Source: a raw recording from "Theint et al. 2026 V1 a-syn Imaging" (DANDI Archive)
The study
Lewy body dementias involve alpha-synuclein aggregates in cortical neurons and impaired visual perception. The authors inject primary visual cortex (V1) of Thy1-jRGECO1a mice with alpha-synuclein pre-formed fibrils, which seed aggregates, or a control solution, and image the awake mice through a cranial window over the following months.

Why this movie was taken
It is one of many recordings of spontaneous and visually evoked activity, here 3 months after injection; the file does not say which injection this mouse got. Two-photon imaging of upper-layer V1, awake and head-fixed. jRGECO1a (shown in gray) brightens when neurons fire; it does not report aggregates. Left: fluorescence. Right: same field, rise above each pixel's 30th percentile in the clip (dF/F, black 0% to white +78%); faint flickering grain is photon noise. By protocol, gratings drifting in one of 8 directions were shown to the opposite eye for 1 s, with 3 s of gray screen between; onset times and directions are not in the file. Excerpt of 60 s from a 150 s recording at 10 Hz, 4 raw frames averaged (0.4 s per frame), rigidly aligned; motion in depth and bleaching are uncorrected. Pixels 1.1 µm.

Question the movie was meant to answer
How does neuronal activity in this field behave over time while gratings are shown, and which places change, when and how often?

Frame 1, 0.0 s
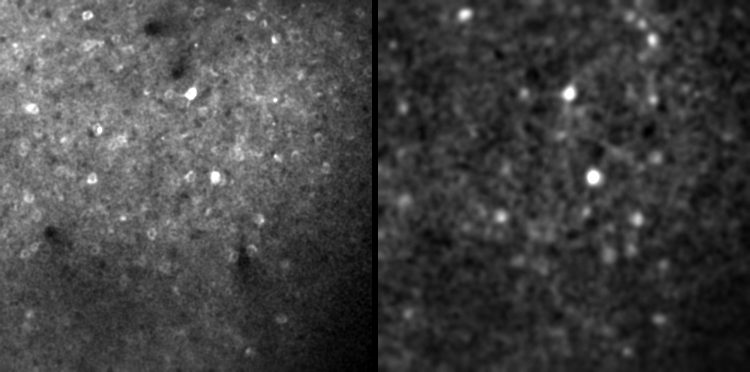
This field is a sheet of upper-layer V1 in an awake mouse, where Thy1 drives jRGECO1a mainly in excitatory pyramidal neurons. Many somata appear as rings because an export signal keeps the sensor out of the nucleus [PMC6181368]. The haze between them is neuropil, the unresolved dendrites and axons, and the dark gaps are probably blood vessels. When a neuron fires, calcium enters through voltage-gated channels and binds the sensor. In anaesthetised Thy1-jRGECO1a mice the V1 signal halves about 0.11–0.18 s after the last response peak [PMC6181368], and after viral expression in about 0.4 s [PMC4846379], so each 0.4 s frame mostly shows spiking within it or just before. V1 neurons are typically tuned to orientation or direction, so each grating should recruit a different small subset, on top of spontaneous and movement-related firing. The wider study asks whether seeded alpha-synuclein alters this activity, but this mouse's injection is unknown.

Activity is already uneven. Two central neurons are far above their own baselines, and faint strands leaving the upper one are probably its dendrites, also loaded with calcium. A few cells near the top edge and several weaker ones elsewhere are raised, while most ringed somata are near baseline. The neuropil is raised too, by about 14% across the field, so a sparse set of strongly firing cells sits on broad, shared input. Whether a grating is on cannot be told.

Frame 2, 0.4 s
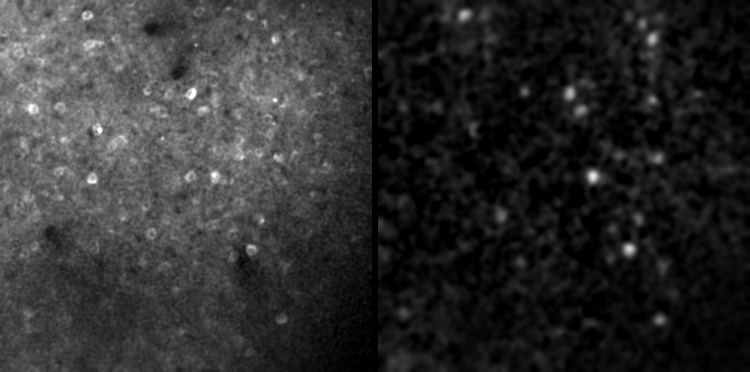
Activity is falling back over most of the field while a few different neurons become active. The two central neurons drop from their peaks: the upper one fades most, its dendritic strands are lost, and the lower one remains well above baseline. This fits slower or stopped firing as calcium is pumped out and leaves the sensor. Several weaker cells fade too.

Against this decline, a neuron beside the dark, probably vascular gap below centre rises clearly, and one next to the upper central neuron appears, so firing is probably not synchronous across cells.

The neuropil also darkens broadly, from about 14% to about 4% above baseline. The shared input that raised it, from a grating or from arousal, is therefore probably ending, and this sensor clears fast enough in Thy1 mice to follow it within one frame [PMC6181368]. Small bright specks that do not follow activity keep their contrast and the ring pattern barely changes, so a shift in depth is not needed to explain the dimming or the newly visible somata. One interval cannot say what the input was.

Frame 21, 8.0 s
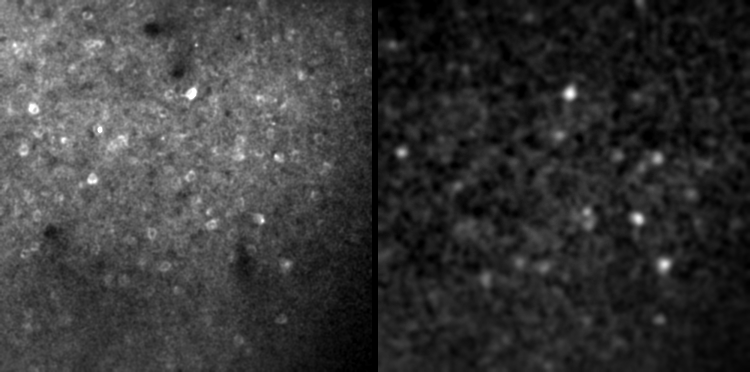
Activity across the field rises and falls, and each rise involves a different set of neurons. After the early activity the field is nearly silent by 0.8 s, the cell beside the dark gap being the last to fade. From 2.8 s the neuropil builds to about 10% above baseline at 3.6 s, strongest over the upper field with a few somata at the top edge and right of centre. It then shifts to the lower field at 4.0–4.4 s, as a separate handful of cells rises below centre and at the left edge. The field is near-silent from 4.8 to 5.6 s, apart from one neuron below centre.

A second broad rise comes at 6.0–6.4 s, again over the upper field, with upper-right neurons and one in the lower-left corner firing. It thins to a sparse set at 6.8 s before the stronger group now.

Some neurons return: the upper central one, barely raised at 4.0 s, is strongly active again, and one right of centre that was active at 0.4 s is up. The lower central neuron and the one beside the dark gap are at baseline, while a cell below and right of the gap and one near the left edge are newly bright.

High points near 0, 4 and 8 s match the 4 s grating cycle, and changing membership would fit changing directions, but the rise at 6.0 s falls between them and may reflect arousal or spontaneous input.

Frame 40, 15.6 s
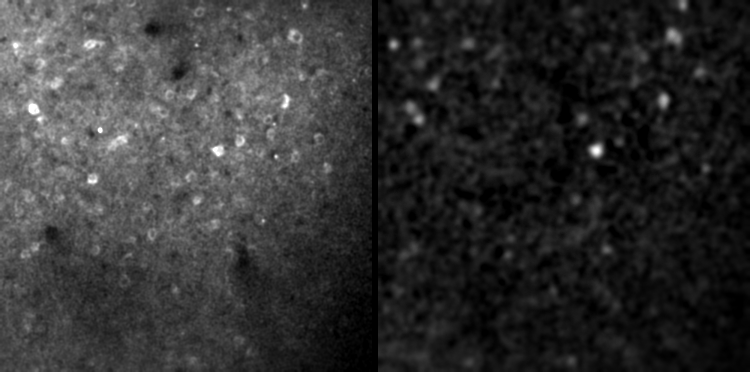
The field keeps handing activity from one sparse set of neurons to another. The upper central neuron is back at baseline by 9.2 s, while two cells at the left edge and one at upper right become active, and a scattered group follows at 10.4 s. A neuron in the upper-right corner stays raised from 9.2 to 12.4 s, much longer than the sensor needs to clear, so it must keep firing. A cell toward the right edge recurs at 9.2, 10.4, 13.2 and 14.4 s, so membership is not wholly new each time.

At 12.0 s the neuropil brightens broadly, by about 15%, most at the lower left. Small fixed specks blur in that frame together with the somata, so the tissue was briefly displaced, but the rise persists at 12.4 s as they sharpen again. It therefore probably reflects shared input and extends the roughly 4 s rhythm. From 13.2 to 13.6 s a neuron left of centre fires intensely over dark neuropil, then falls near baseline by 14.4 s, consistent with a brief burst. A neuron right of centre, weakly raised since 13.2 s, peaks at 15.2 s and is still strongly active, with only a few others up.

These off-rhythm peaks show that strong somatic firing is not confined to the 4 s high points; some is probably spontaneous.

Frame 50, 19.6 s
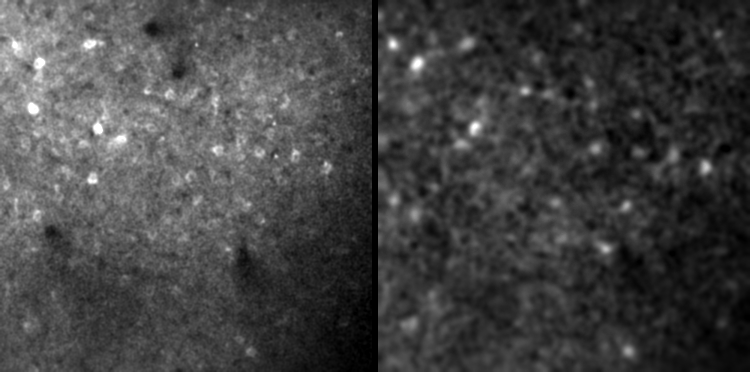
The network quiets, then rebuilds through single neurons before the neuropil brightens sharply. The right-of-centre cell is weak at 16.0 s and off by 16.4 s. By 16.8 s almost the whole field is dark, with one modestly raised cell below centre, and at 17.2 s it reaches its low point. At 17.6 s a neuron just below centre and one left of centre fire, and at 18.0 s upper-right and right-of-centre neurons join. By 18.8 s the right-of-centre cell is strong again alongside upper-left and upper-right neurons, while the surround climbs slowly to about 7% above baseline. Such staggered firing is probably spontaneous or driven by each cell's own inputs.

Now the neuropil doubles to about 14% in one step, most toward the left, as the upper-left cell stays bright. The left-of-centre neuron fades while its neighbour brightens, and the upper-right cell is off, its calcium cleared.

The timing suits shared input near the 4 s cycle. The neuropil was only moderate at 16.0 s, so not every cycle brings a peak. However, the drop that follows is again in place at 16.8 s, as it was at 0.8, 4.8, 8.8 and 12.8 s. The fall may mark the cycle more reliably than the rise.

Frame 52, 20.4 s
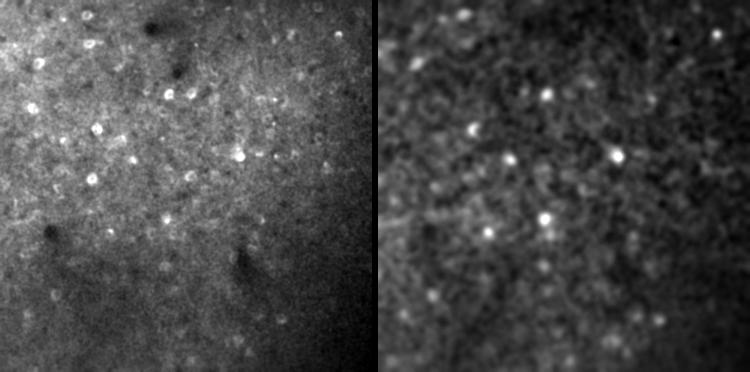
The broad rise reaches its strongest level so far, about 16% above baseline, and its active neurons change within it. The upper-left cells and one toward the right edge fade from their peaks, while a left-of-centre neuron peaks at 20.0 s and then dims. A soma below centre, one just above centre and one right of centre climb together over three frames, the last going from near baseline at 19.6 s to among the strongest now, joined by cells near the centre and lower left. The neuropil is highest over the left and lower field, so these cells are probably firing on shared input that is still growing, perhaps from a grating, with staggered onsets reflecting each cell's own inputs and threshold.

The steady climb of the same somata in place makes spiking the likeliest cause. The left-of-centre cell is raised as a crescent, but this comes from a very bright compact spot inside one side of its soma that does not change with activity. The spot probably is sensor stored in lysosomes, where jRGECO1a accumulates [PMC4846379], so only the rest of the soma reports calcium.

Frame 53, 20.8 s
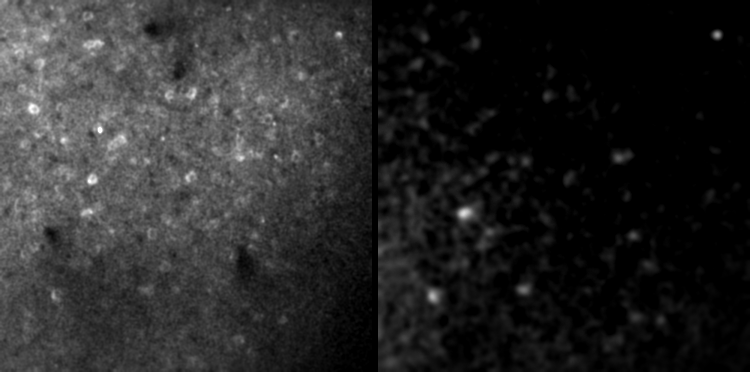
Shared input ends abruptly: the neuropil falls from about 16% above baseline to near zero over most of the field within one 0.4 s step, with a weak residue at the left and lower left. The right-of-centre neuron and the cells just above and below centre drop with it. They are not extinguished, however: each keeps roughly a fifth to a half of its brightness above its surround. In Thy1-jRGECO1a mice the signal halves in 0.11–0.18 s after firing stops [PMC6181368], so neurons that fell silent around the frame boundary would look like this. The drop is fast, but calcium clearance can account for it.

Fixed bright specks and the resting rings of the silenced cells stay in place, which gives no sign that the tissue moved. Rings at the upper left stand out more because the haze around them has dimmed. In the left-of-centre soma only the unresponsive bright spot remains.

Against the collapse, a neuron at lower left brightens, a cell below it stays raised, and the upper-right corner neuron remains active. Some cells therefore fire just as the shared drive ends.

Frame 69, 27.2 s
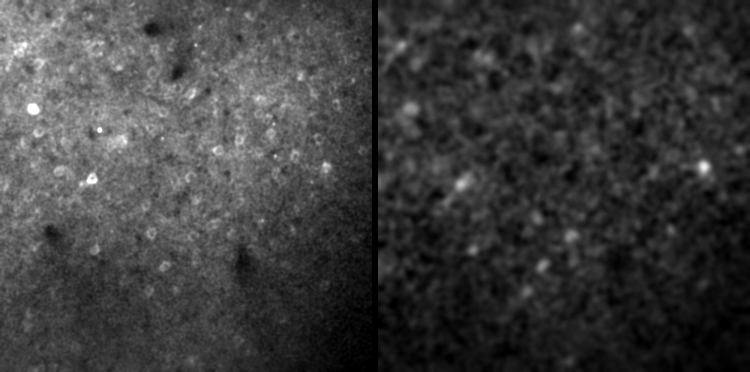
The field alternates brief firing in single neurons with short, broad rises. At 22.0 s a left-of-centre neuron fires intensely over dark neuropil, joined at 22.4 s by its neighbour and by a strong upper-right neuron; by 22.8 s the first is only weakly raised, consistent with a short burst and calcium clearance. A left-edge neuron stands out at 24.0 s as the neuropil rises modestly, and peaks at 24.4 s as the neuropil falls.

Nearly everything is quiet at 24.8–25.2 s. At 25.6 s the neuropil rises again, mainly at the upper left, with a neuron there firing strongly. A lower-left neuron is strongly active at 26.0 s, and by 26.4 s the field is silent once more.

The neuropil is now broadly raised, by about 15% at the upper left, with a right-edge neuron and scattered weaker cells. This is probably shared input from a grating or arousal. The high at 24 s and the drop by 24.8 s fit the 4 s cycle, but rises at 25.6 and 27.2 s do not follow it simply. The streak beside a left-of-centre soma may be an active dendrite, though it is too faint to be sure.

A cluster of upper-right cells that lit up together at 22.0–22.4 s did so without any change in the fixed specks, so it was probably firing.

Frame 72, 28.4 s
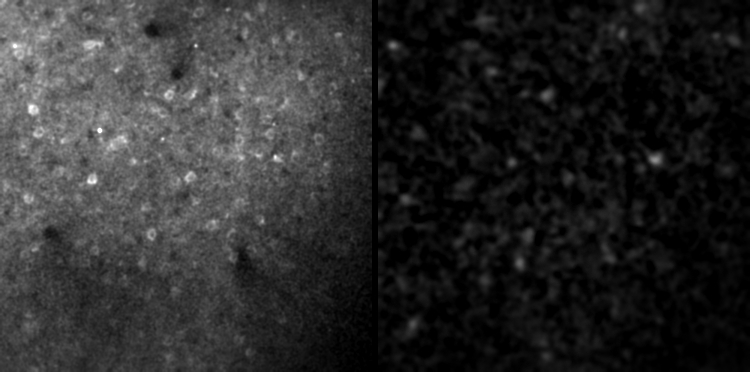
The broad rise ebbs and the field falls toward silence, while one upper-left neuron gives a clear sign of real firing. At 27.6 s that neuron brightens strongly as the neuropil stays raised, along with a few cells just below centre; it then dims in steps through 28.0 s to a weak residue now. Because this sensor clears within a few tenths of a second in Thy1 mice, so gradual a decline suggests that spiking tapered off rather than stopped at once.

The right-edge neuron is different: it falls most of the way to baseline within 0.4 s, as expected if its firing simply stopped. The neuropil halves to about 5% above baseline by 28.0 s and is near 3% now, fading more gently than in the earlier one-step collapses. Input has probably subsided. The streak I considered an active dendrite becomes a crescent beside its soma and then fades, so its identity stays open.

A right-of-centre neuron is modestly raised now, against a quiet surround. No new rise has come at 28 s; the field is instead declining through it, so this cycle lacks a peak of its own.

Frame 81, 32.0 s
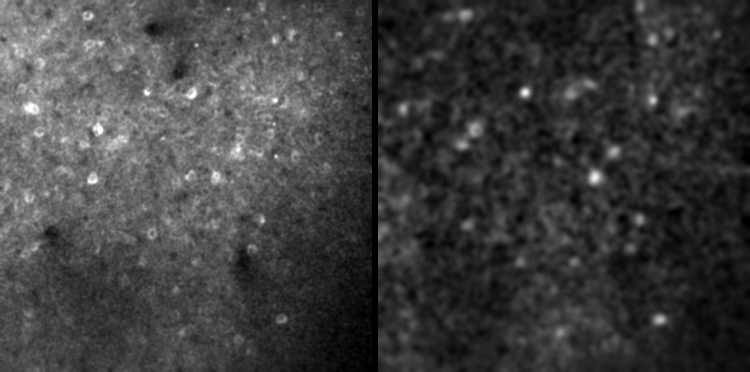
The field falls into its deepest quiet so far, then two different sets of neurons rise in quick succession. By 28.8 s nearly every cell is at or below baseline, and by 29.6 s somata and neuropil have dimmed together. The same rings stay in view and the fixed specks keep their contrast, so input and spiking have probably ceased rather than the tissue moved or the illumination changed.

At 30.4 s the neuropil rises with an upper-left neuron and several upper-right ones. The upper-left cell dims in steps through 31.2 s; the strongest upper-right cell, already rising at 30.0 s, is nearly gone by 30.8 s, which is fast but possible for this sensor if it stopped firing within the previous frame. After a near-silent 31.2 s, the neuropil is raised again. The lower central neuron seen at 0.0 s and a neuron above centre are strongly active, and a lower-right soma has risen in two steps.

This second set is much like the one at 0.0 s: about eight cells recur, including the two central neurons, the one above centre and an upper-right one. The same ensemble may therefore be responding to the same input, perhaps a repeated grating direction. The rise at 32.0 s falls on the 4 s cycle, and the one at 30.4 s, being off it, may reflect arousal or spontaneous activity.

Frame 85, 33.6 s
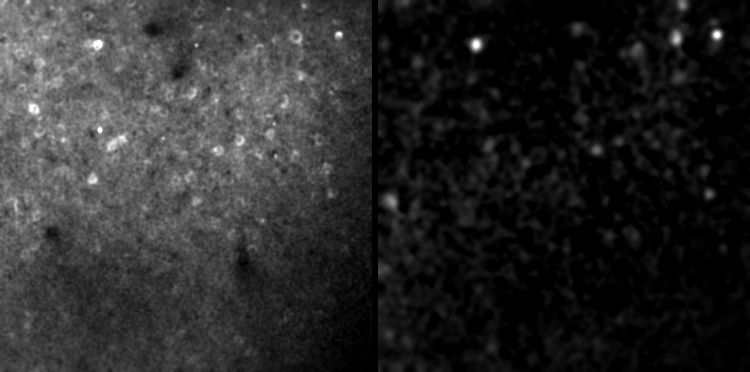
The broad input subsides, and firing continues in single neurons over a quiet surround. At 32.4 s the neuropil is at its highest for this rise while an upper-right pair brightens and the right-of-centre neuron dims. By 32.8 s the neuropil has collapsed on the right but keeps about 11% at the lower left, and the pair has faded with it. Fixed specks keep their contrast across this step, so the drop is probably the end of shared input, arriving earlier on one side of the field than the other. The left-of-centre soma is reduced to its unresponsive bright spot because its own calcium signal has gone.

A right-edge neuron fires strongly at 32.8 s and then dims in steps, as expected for a brief burst and calcium clearance. An upper-right corner cell peaks near 33.2 s and stays bright, which this fast sensor allows only if spiking continues. One upper-left neuron, moderately raised since 32.4 s, peaks at 33.2 s and fades, and another fires strongly now.

The lower-right soma faded gradually through 33.2 s, which suggests that its firing tapered off. These staggered onsets just after the collapse are probably spontaneous or cell-specific, though delayed visual responses cannot be excluded.

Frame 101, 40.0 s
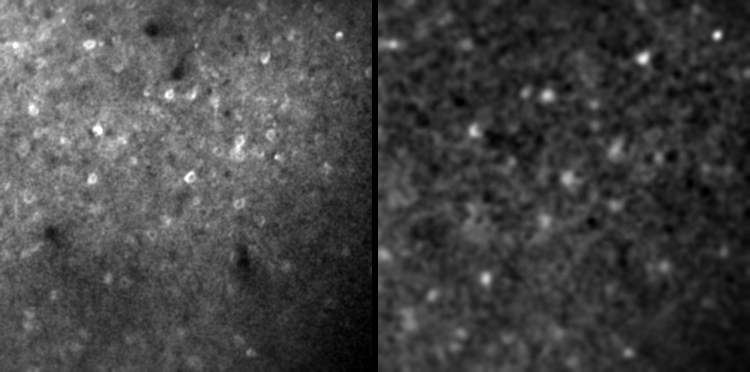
The field goes quiet and then enters a broad rise, with neuropil brightening together with about ten scattered neurons. At 34.0 s a left-edge neuron fires very strongly over dark neuropil and fades by 34.8 s, when a lower-left cell that began at 34.4 s is still active. At 35.6 s the neuropil is modestly raised and another lower-left neuron is strongly active beside a weaker neighbour. Three other cells, below and right of centre, take over at 36.0 s. All are gone by 36.8 s, and the surround is dark through 38.4 s and still low at 38.8 s, with only isolated cells raised; a neuron just below centre fires at 39.2 s.

The neuropil is now up across the left, centre and lower field, with active somata from the upper right to the lower left. This is probably shared input from a grating or arousal. Rises near 32, 36 and 40 s, each followed or preceded by near-silence, suit the 4 s rhythm, though onsets remain unknown.

Fixed specks are softened in the last frame, so the tissue moved slightly there and may blur some cells. The upper-right corner cell, off at 37.6 s, has been raised since 38.8 s without a break, so it is probably firing repeatedly.

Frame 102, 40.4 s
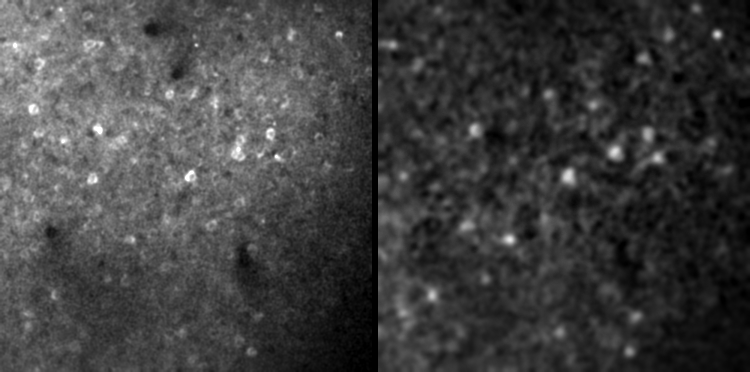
The broad rise begins to ebb, but firing continues in a tighter group of neurons at and right of centre. The neuropil darkens slightly over the upper and central field and keeps a stronger rise at the lower left, so shared input is probably waning unevenly. The central neuron stays strongly active and brightens slightly. Right of it, a diffuse soma becomes compact and bright as two neighbours also rise, perhaps through later or continued spiking on the same input.

A thin process now runs from one of these neighbours toward the centre. It may be a calcium-loaded dendrite, but one frame cannot establish this.

Other cells change over as well. A bright lower-left soma loses more than half of its signal, as expected when firing stops, while another soma between it and the centre, already weakly raised, brightens. The specks that were softened at 40.0 s are sharp again, so part of the crisper outline of the somata is the tissue returning to place. The central, left-of-centre and upper-right corner cells are bright in both frames, so they have probably kept firing across the step.

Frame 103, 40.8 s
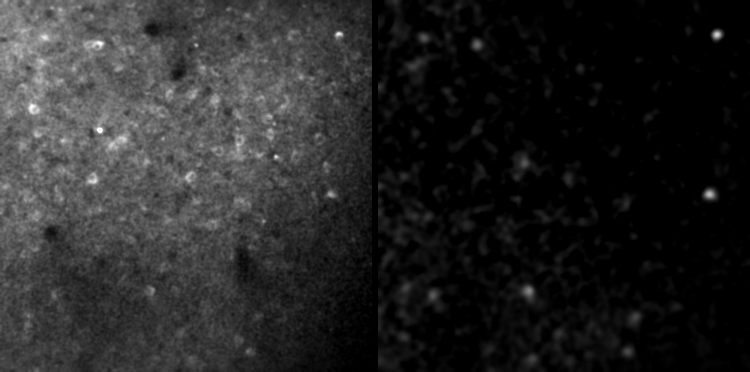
The broad rise ends in one 0.4 s step, with the central neuron, the group to its right and the left-of-centre cell all falling to near baseline as the neuropil darkens. Only a weak residue remains at the left and lower field. Shared input has probably ended, and in Thy1-jRGECO1a mice, where the signal halves in 0.11–0.18 s [PMC6181368], clearance can bring silenced cells down this fast. Fixed specks hold their contrast and the resting rings of the silenced cells remain in view, so a shift in depth is not needed. In the left-of-centre soma the unresponsive bright spot is again all that is left, as after the collapses at 20.8 and 32.8 s.

The upper-right corner cell stays bright through the change, so it is probably still firing after the shared input has gone. A right-edge neuron, the one that fired at the same point of the collapse at 32.8 s, is newly bright, as is a lower-left soma. Such cells may be released or driven as the common input ends, though two repeats could be coincidence. The thin process disappears with its neighbour's activity, which would fit a dendrite but does not prove it.

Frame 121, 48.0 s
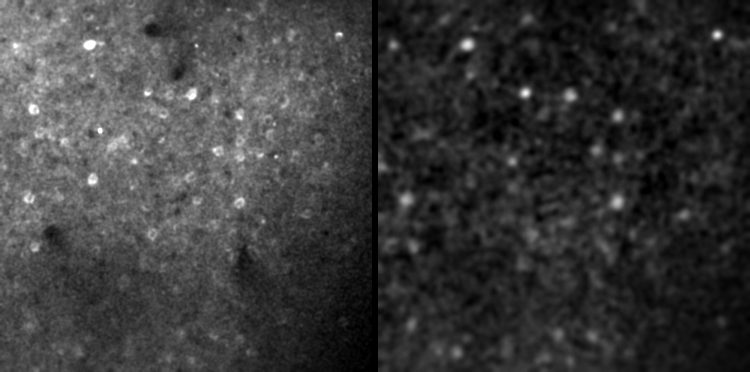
The network falls nearly silent, then passes through two separate rises in which different neurons take turns firing. At 41.2–41.6 s the upper central neuron fires strongly in an otherwise dark field, and by 42.0 s somata and neuropil are at or below baseline almost everywhere, though many rings remain visible.

From 42.8 s the neuropil rises broadly, and at 43.2 s three neurons from lower left to centre are active. At 43.6–44.4 s an upper-right neuron takes over, firing very strongly, as the surround fades from the lower field upward. At 44.8 s the field is silent again.

The second rise starts at 45.6 s, when a neuron right of centre fires strongly; it is off by 46.8 s. Its neighbour is most intense at 46.0 s, dips, peaks again at 47.2 s and is only weakly raised now, so it probably fires repeated bursts. About ten scattered neurons are now active, the upper-left one among the strongest, with the neuropil about 10% above baseline.

The silence at 44.8 s splits this period in two, so prolonged arousal alone does not explain it. The drop soon after 44 s and the high at 48.0 s suit the 4 s cycle, while the rise at 45.6 s comes from something else. The upper-right corner cell, mostly quiet since 41.6 s, fires again now.

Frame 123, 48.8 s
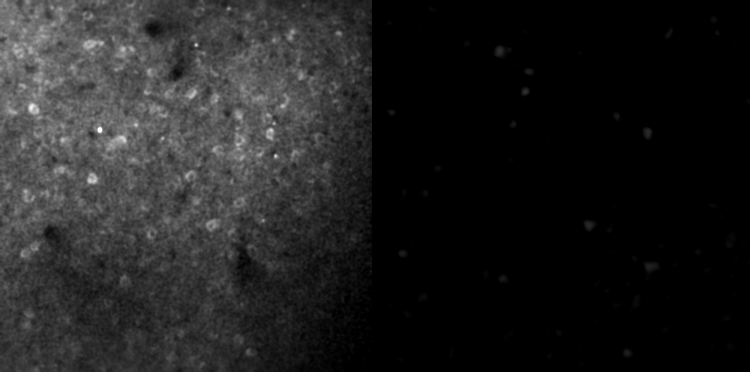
The raised state ends in two steps, first unevenly and then almost everywhere at once. At 48.4 s the neuropil partly darkens, most on the right, and the upper-left neuron drops to a weak residue. One of the upper-central neurons fades while its neighbour stays strong and even brightens, and a cell near the upper-right corner brightens. A right-of-centre neuron dims in steps, as expected when firing stops and calcium is cleared. This fits waning shared input, with each cell stopping at its own time.

Now somata and neuropil lie at or below baseline nearly everywhere, leaving only faint residues. Cells this bright can fade within 0.4 s if they stop firing together, because the signal in Thy1-jRGECO1a neurons halves in 0.11–0.18 s [PMC6181368]. The fixed specks keep their contrast, so neither a shift in depth nor dimmer illumination explains the collapse; the network has probably fallen silent. New rings at the upper left and below centre are resting cells that show up better once the haze around them has gone. The fall again comes about 0.8 s after a multiple of 4 s, as after 0, 4, 12, 20 and 40 s, so it is probably tied to the stimulus cycle.

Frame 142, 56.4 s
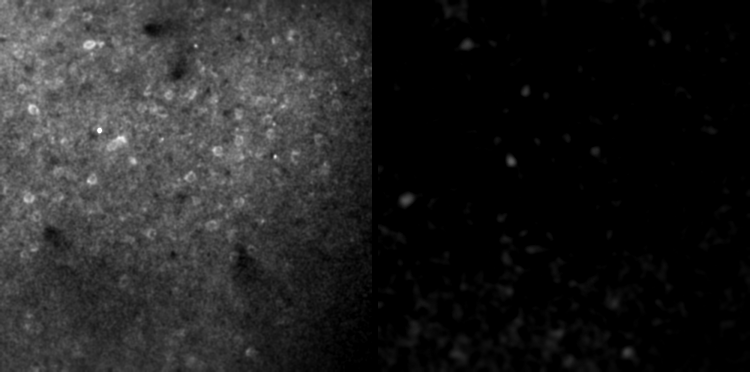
Activity returns in small steps, with single neurons firing strongly inside weak, shifting neuropil rises. At 49.6–50.0 s an adjacent lower-left pair is active in a near-silent field; the same pair lit up during the silence near 37 s, so a few neurons seem to fire when the rest are quiet. At 50.4–50.8 s the neuron just below centre fires intensely and then dims in steps, as the neuropil rises, first broadly and then mostly at the left. A group right of centre and below it follows at 52.0–52.4 s.

By 52.8 s only the upper field is slightly raised, with a long streak at the upper right that may be an active neuron's dendrite. At 54.0 s an upper-right neuron is strongly active and largely clears by 54.4 s; two left-side cells follow, and at 55.2 s another upper-right neuron fires for a single frame while the first is weakly raised again. Different timing in neighbouring cells favours real, cell-specific firing.

The lower neuropil rises modestly at 56.0 s with the rest of the field dark, and it has faded now, leaving a left-edge and a left-of-centre neuron weakly active. Shared input may be patchy here. Small highs at 52.0 and 56.0 s keep to the 4 s cycle, but they are much weaker than earlier ones.

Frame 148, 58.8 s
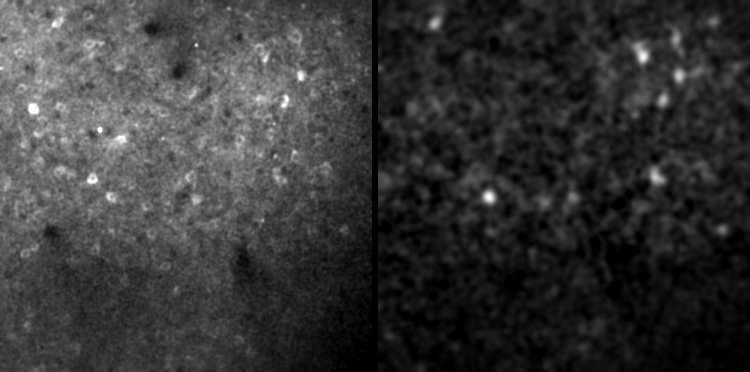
The network passes through near-silence at 56.8 s, then rebuilds over about two seconds from single neurons into a broad rise. The neuropil brightens modestly from 57.2 s, as an upper-right neuron becomes active. At 57.6 s a neuron just below centre fires intensely, then dims stepwise to a faint residue by 58.8 s. Its ring was already in view before the burst and stays in place, so this is some of the clearest evidence here of real spiking. In anaesthetised Thy1-jRGECO1a mice the signal halves in 0.11–0.18 s [PMC6181368], so a decline this slow suggests that spiking continued at a falling rate.

A different upper-right neuron rises at 58.0 s and stays up as neighbours join. The first one fades, then returns, perhaps with a second burst. The neuropil is now raised by about 10% over the upper field and 5% over the lower, suggesting growing shared input from a grating or arousal. The gradual climb toward the next multiple of 4 s resembles the build-up before 4 and 20 s. The bright neuron left of the centre was already faintly raised at 58.4 s before firing strongly now, so its rise is probably spiking too.

